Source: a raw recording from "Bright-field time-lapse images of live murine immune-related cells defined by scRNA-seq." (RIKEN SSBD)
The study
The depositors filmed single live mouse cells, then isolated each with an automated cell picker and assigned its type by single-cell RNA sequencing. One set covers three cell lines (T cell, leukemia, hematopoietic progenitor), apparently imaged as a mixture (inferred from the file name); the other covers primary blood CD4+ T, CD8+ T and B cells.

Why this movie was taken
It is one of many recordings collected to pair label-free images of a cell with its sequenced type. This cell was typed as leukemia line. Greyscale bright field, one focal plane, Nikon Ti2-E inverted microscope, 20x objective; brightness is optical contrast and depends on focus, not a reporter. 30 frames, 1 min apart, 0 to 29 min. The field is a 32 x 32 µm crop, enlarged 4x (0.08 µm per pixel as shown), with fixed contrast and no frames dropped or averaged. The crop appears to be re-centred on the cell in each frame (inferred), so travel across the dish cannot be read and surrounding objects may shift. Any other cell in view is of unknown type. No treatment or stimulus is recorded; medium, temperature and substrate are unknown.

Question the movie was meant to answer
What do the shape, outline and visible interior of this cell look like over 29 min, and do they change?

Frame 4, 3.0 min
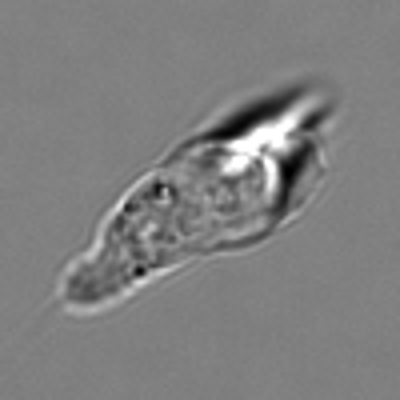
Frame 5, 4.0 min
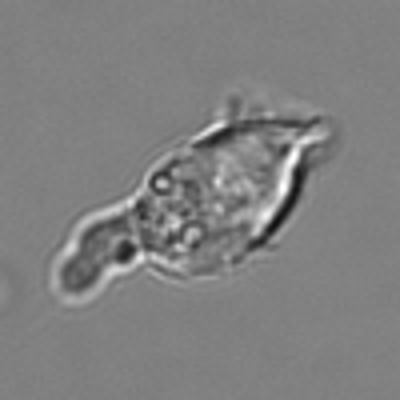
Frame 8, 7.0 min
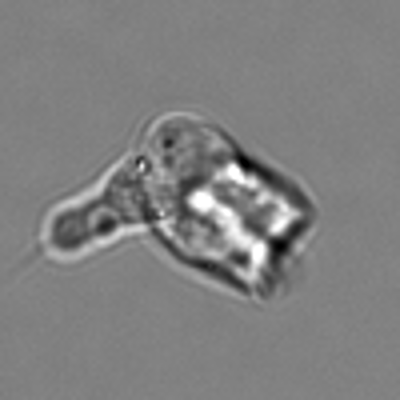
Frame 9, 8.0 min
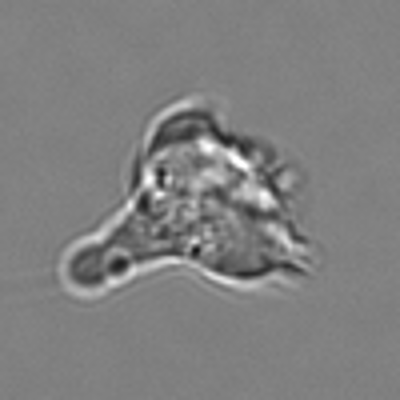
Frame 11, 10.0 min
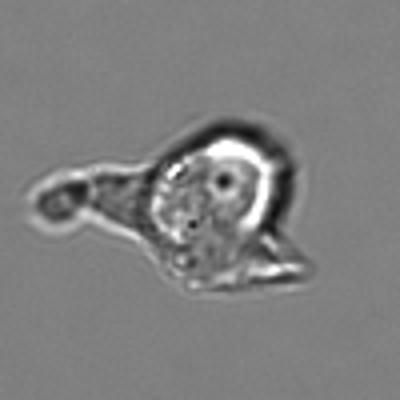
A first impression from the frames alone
The rear thread sweeps about 150° in one direction, then turns back, as if the cell orbits a fixed anchor. Seen: by eye, the thread points down-left at 3 min, almost straight left at 8 to 12 min, up-left at 15 to 19 min, and straight up or slightly past it at 22 to 26 min. It then swings back by roughly 40 to 50° by 29 min. It looks straight wherever it is visible, over 10 µm or more in several frames. The notes describe separate swings but not this cumulative one-way sweep. Inference: if the far end is fixed, a re-centred crop would turn an orbit around the anchor into exactly this rotation, so the thread may preserve travel information that the crop removes. Alternative: the thread is simply dragged behind a cell that steers steadily one way and then the other.

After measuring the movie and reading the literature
A crawling cell's rear thread swings around
A fine thread behind one crawling mouse leukemia cell swings about 140 degrees and then part of the way back; the cell is not circling one fixed anchor, but whether the thread sticks at a series of points or is mostly dragged is not settled.

The test that mattered most came out weaker than hoped. In one cell, three successive sticking points fit all 19 measurable thread lines to 1.6 px, but threads simulated as merely dragged along the cell's real path are often fitted about as well: median near 2 px for most lengths, and 6.1% of all simulations do as well or better. Stepwise re-pinning is therefore a possibility, not a finding.

The swing itself is secure. The thread turns from 228 to 86 deg between 3 and 26 min and returns to 128 deg by 29 min, with a flat stretch at 15-19 min. Cropping only translates the view and cannot rotate the thread.

The cell's travel, apparently lost in cropping, was recovered from a faint fixed background pattern: 234 of 237 frame pairs agree, and the method worked in five of five other movies. Whether the pattern belongs to camera or dish is undecided. In another leukemia movie a knob on a thread stays within about 0.1 um in five of five late frames while moving 20 px in the crop; three earlier frames show a drift of about 3 px.

One fixed anchor for the whole sweep is rejected: lines miss it by 11.8 px, no better than ignoring travel. The first reader's own refutation test was met. Thread direction is nonetheless tied to travel, so the thread does preserve travel information, as that reader guessed.

Some holding at the dish remains the best reading, mainly because of 15-21 min. The best directly fitted dragged thread is wrong by 17 and 28 deg at frames 21 and 22, where the observed lines meet near one point, and in frame 22 the thread signal stops there. Against this, only one of ten frames with a fitted anchor in view shows a clear end; in four the thread continues past, and the rest are undecided. Frames 16-20 are nearly parallel and add little. The first and third points were never seen as ends, four anchors fit slightly better than three, and a dragged thread of changing length was not simulated.

Seen: direction, recovered travel and one thread end. Inferred: membrane, adhesion, tension. Steering is untested. Nothing here extends beyond one cell.

Anchored retraction fibres, stationary end vesicles behind amoeboid cells and attached rears of inhibited T cells are known; what is left is a measured swing in one leukemia cell. The record has no paper and does not mention it. Uncropped recordings focused on the dish surface with a membrane dye, or cutting the thread, would decide between pinned and dragged.

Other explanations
1. One fixed anchor orbited throughout (first reader): 11.8 px rms over 19 lines, no better than ignoring travel (11.5 px), best angular rms 16 deg. The reader's own refutation test, lines not sharing a point, came out against it. 0.03.
2. Thread dragged behind a steering cell, without pinning: best direct fit 10 deg rms, failing mainly at f21-22; a straight chord to the earlier path 17 deg. But dragged simulations are fitted almost as well by three anchors, and the thread points back along the tip path (median error 16 deg at 5 min lag). A thread whose length varies, or with friction along its length, was not simulated and could do better. 0.3.
3. Pre-laid thread that peels, slides or breaks in steps: not separable from re-pinning. In f22 nothing is detected beyond the anchor toward anchor 1 (0.59, null 95th percentile 0.90), but f16-20 gave only 0.8-1.3 there, so this is weak. Counted within 'held'.
4. Artefact of cropping or processing: the crop is re-centred by translation only, so it cannot rotate the thread; fixed contrast, no averaging, no frame dropped. Enlargement could blur the fine thread, not turn it. The recovered pattern may belong to the camera (a check undecided), leaving stage error uncorrected. Defocus can hide a thread end. 0.02 for the sweep itself.

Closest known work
Nearest: PMC7617726 (opened, passages): retraction fibres are anchored to the substrate, tens of um long; turning cells leave fewer. Same: a thin trailing thread behind a turning cell. Differs: review of migrasomes; no swing or anchor geometry in the passages read. Left as new: only this measured swing in one leukemia cell.
PMC12887596 (opened, passages): Dictyostelium leave retraction fibres whose end vesicles stay stationary; some fibres float off the glass. Same: amoeboid cell, stationary end structure, like the knob in plate13_16. Differs: fluorescence, no rotation measured in the passages read.
PMC2994845 (opened, passages): calpain-inhibited T cells keep the trailing edge attached and shed LFA-1 clusters behind. Same: rear adhesion in a moving lymphocyte. Differs: inhibited cells, broad tail.
PMC8230032 (opened, passages) and PMC4928115 (abstract only): neutrophil tethers with substrate anchor points. Differs: pulled by flow, not crawling.

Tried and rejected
- Single anchor: 11.8 px rms.
- Shuffled, mirrored, negated and zero travel and circular time shifts (best 5.6 px): these reject a thread unrelated to travel, not a dragged thread.
- Three-anchor fit as proof of re-pinning: withdrawn after the dragged-thread simulations.
- f21 as a visible thread end: withdrawn, the crop ends there.
- Sub-pixel test of camera versus dish pattern: SD 0.23-0.25 px, undecided.
- Knob detection in plate13_16: wrong spots in a check, usable frames dropped in a check, redone in a check.
- Dark object at top-left of f22 as anchor 1: one frame only, not used.
- Cutting the thread or imaging its far end: not possible with these files.

